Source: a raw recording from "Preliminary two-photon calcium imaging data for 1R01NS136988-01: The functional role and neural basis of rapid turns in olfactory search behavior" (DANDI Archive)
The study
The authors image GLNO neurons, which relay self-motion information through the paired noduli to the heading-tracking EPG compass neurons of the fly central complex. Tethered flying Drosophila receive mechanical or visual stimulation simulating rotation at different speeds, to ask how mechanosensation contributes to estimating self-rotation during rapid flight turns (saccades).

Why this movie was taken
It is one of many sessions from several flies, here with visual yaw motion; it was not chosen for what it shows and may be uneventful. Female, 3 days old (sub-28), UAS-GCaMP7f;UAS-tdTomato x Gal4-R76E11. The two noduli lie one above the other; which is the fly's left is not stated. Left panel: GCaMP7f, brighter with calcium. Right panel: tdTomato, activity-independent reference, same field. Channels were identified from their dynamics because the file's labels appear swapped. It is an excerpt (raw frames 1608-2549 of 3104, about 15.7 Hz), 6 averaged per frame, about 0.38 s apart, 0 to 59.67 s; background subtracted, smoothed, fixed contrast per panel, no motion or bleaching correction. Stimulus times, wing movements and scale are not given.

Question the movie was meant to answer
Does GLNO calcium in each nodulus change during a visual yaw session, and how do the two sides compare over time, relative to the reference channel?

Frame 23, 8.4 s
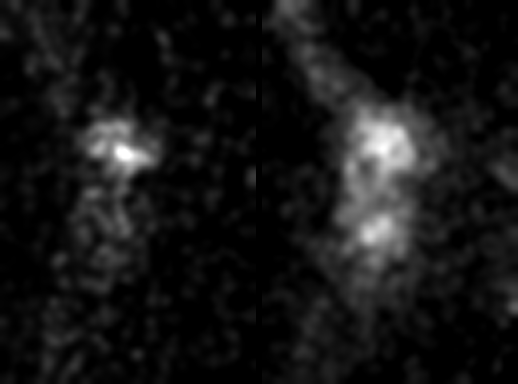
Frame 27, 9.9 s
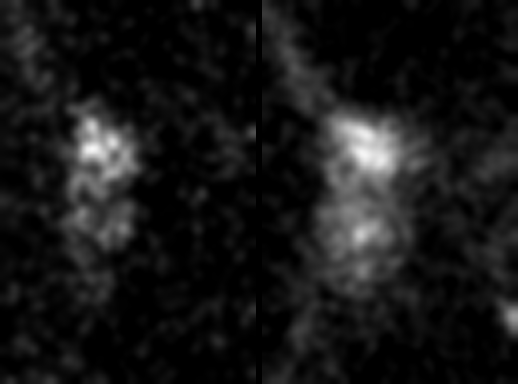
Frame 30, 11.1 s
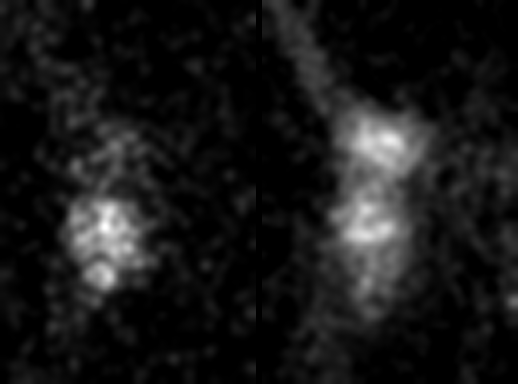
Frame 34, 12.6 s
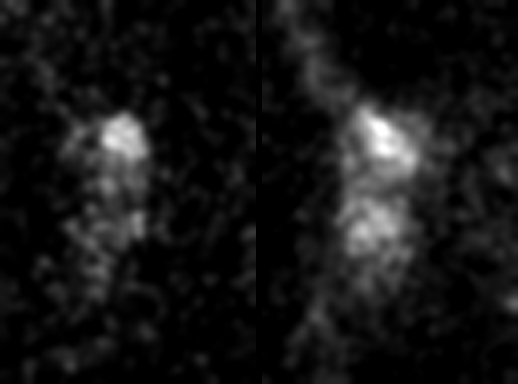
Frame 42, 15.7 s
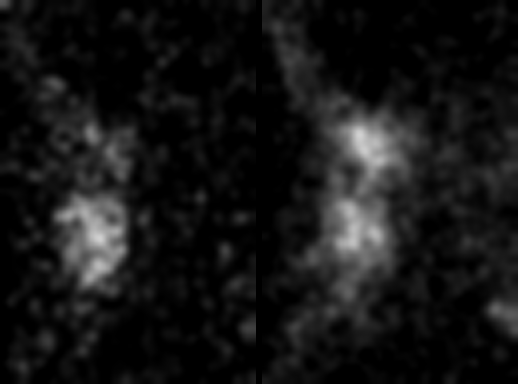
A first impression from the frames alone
The brain itself shifts sideways at about the same phase of each cycle, late in the upper-side bout. Seen, by eye on the contact sheets: between 8.4 and 9.9 s, 21.8 and 23.0 s, 32.1 and 34.4 s, 45.9 and 47.0 s, and 57.8 and 59.7 s, the noduli move the same way in both channels. A bright tdTomato spot enters or strengthens at the opposite edge of the field near 9.9, 23.0, 34.4-35.6, 47.0-47.4 and 59.7 s, roughly one neural cycle apart. Inference: tissue motion is phase-locked to the GLNO cycle, as would be expected if the fly makes a repeated motor response, such as steering with wings, abdomen or neck, while the upper side is active. The tdTomato recording might then hold a readout of the missing behaviour. It also means calcium and motion are not independent in time.

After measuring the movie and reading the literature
Fly brain jolts before noduli activity changes sides
In one tethered fly the imaged brain tissue jerked sideways 11 times in a minute, about every six seconds and whichever side was active; 9 of the 11 jerks came shortly before activity changed sides in two other flies' recordings, which hints at a link to the visual stimulus but does not rule out an independent rhythm of similar period.

GLNO neurons report rotation to the fly's compass, and in this visual-yaw session their calcium alternates between the two noduli with a period near 12 s. The first reader saw the tissue slide sideways late in each upper-nodulus bout and suggested a turn-related motor act. Stimulus times and wing traces are missing, so the cause cannot be settled here.

The slide is real. Neurite bundle and noduli, registered separately, give the same horizontal displacement, and the GCaMP channel alone repeats it. Simulated bleed-through does not produce it, injected shifts are recovered, and six-frame averaging would suppress any aliased rhythm to under 7%. All five listed intervals hold. Shifts reach almost 4 native pixels; the scale is unknown.

The stated timing is incomplete. There are 11 jerks, and 5 fall while the lower nodulus is active. They recur about every 6.3 s, half the GLNO cycle, and are as common in one activity state as in the other. A motor act tied to the upper side fits poorly.

What sets the timing is open. Recordings from two other flies cover almost the same raw frames, and their GLNO alternation matches this fly's at zero lag, as a shared stimulus schedule would give. Their averaged activity changes sides nine times; a jerk in this fly precedes all nine, by 0.4 to 2.0 s, and 9 of 11 jerks are so followed (circular-shift p 0.013). Because that calcium comes from other animals, motion did not distort it. I lean slightly towards stimulus timing, perhaps through a postural reaction.

Much counts against certainty. A free-running rhythm near six seconds would match all nine switches in 1.8% of simulations, and give leads as tight in 17%. Jerk intervals do not follow switch intervals one by one (p 0.22), this fly's own switches give p 0.067 at best in the same test, and one of the two flies alone is marginal. The pairing was noticed after the fact. Large jerks at this period occur in none of five other movies. Muscle 16 or proboscis rhythms, a known cause of a throbbing fly brain (PMC12648594), remain nearly as likely.

The reader's warning partly stands: motion and calcium may share timing. Motion does not create the alternation, which is clear in flies that barely move. The tdTomato side difference also tracks GCaMP in all six movies, so the reference is not clean.

The record links no paper and does not describe this motion. Brain motion itself is well known; only this timing, in one fly, was not found in print. The stimulus log, wing traces and full session would decide.

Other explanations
1. Endogenous rhythm near 6 s (proboscis, muscle 16, gut), unrelated to the stimulus: about 38%. For: large in one fly only; intervals 5.0-7.7 s; interval test fails and lead tightness p 0.17 against a regular clock; muscle twitch and regular proboscis extension are reported to make the brain throb. Against: 9-of-9 order with other flies' switches (1.8% under a free clock, 0.3% under a renewal rhythm).
2. Motor response specific to upper-side activity (first reader's idea): about 5%. Against: 5 of 11 jerks in lower-side activity, no 12.5 s power.
3. Stimulus-locked equipment motion (counted inside the favoured 50%): about 7%. Against: same-window movies move little (SD 0.66 and 0.21 px against 1.39).
4. Registration, bleed-through or aliasing artefact in dx: under 3%.
5. Motion creates the GLNO alternation: under 2%; 3 of 5 other movies alternate clearly with dx SD 0.2-0.3 px.

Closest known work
Nearest: PMC12648594 (opened), a fly two-photon protocol. Same: the brain 'throbs' when attached muscles twitch, remedied by cutting muscle 16 and fixing the proboscis. Differs: no timing given. What is left as new is only the timing: a roughly 6 s jerk in one flying fly, in both GLNO states, preceding side switches shared with other flies.
- PMC10881393 (opened): proboscis glued to minimise brain motion, frames registered; no stimulus-locked motion in the passages read.
- PMC3922834 (opened): tethered flying flies move head and wings in response to wide-field motion; no brain imaging.
- PMC12214772 (opened): movement displaces the brain and affects calcium signals, red reference correction; larvae.
- PMC5440168 (opened): left-right noduli P-EN calcium tracks turning; not GLNO, not motion.
- PMC9518861 (abstract only): two-channel motion correction.

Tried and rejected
- Upper-phase-specific locking: rejected.
- Large shared motion in every visual fly: not found, 0 of 5 other movies, 4 of them visual.
- Tracking of switch intervals one by one: not found, r 0.33, p 0.22.
- Excluding a free-running clock: only partly achieved, p 0.018 by count, 0.17 by lead tightness.
- Vertical displacement as evidence: dropped, bleed-through biases it.
- Bleed-through and frame-averaging alias as sources of dx: rejected.
- tdTomato as a clean activity-independent reference: doubtful; its side difference follows GCaMP's at r 0.86-0.95 in 6 of 6 movies after registration.
- Mechanosensory movie as a no-motion control: uninformative, its stimulus may itself move the fly.

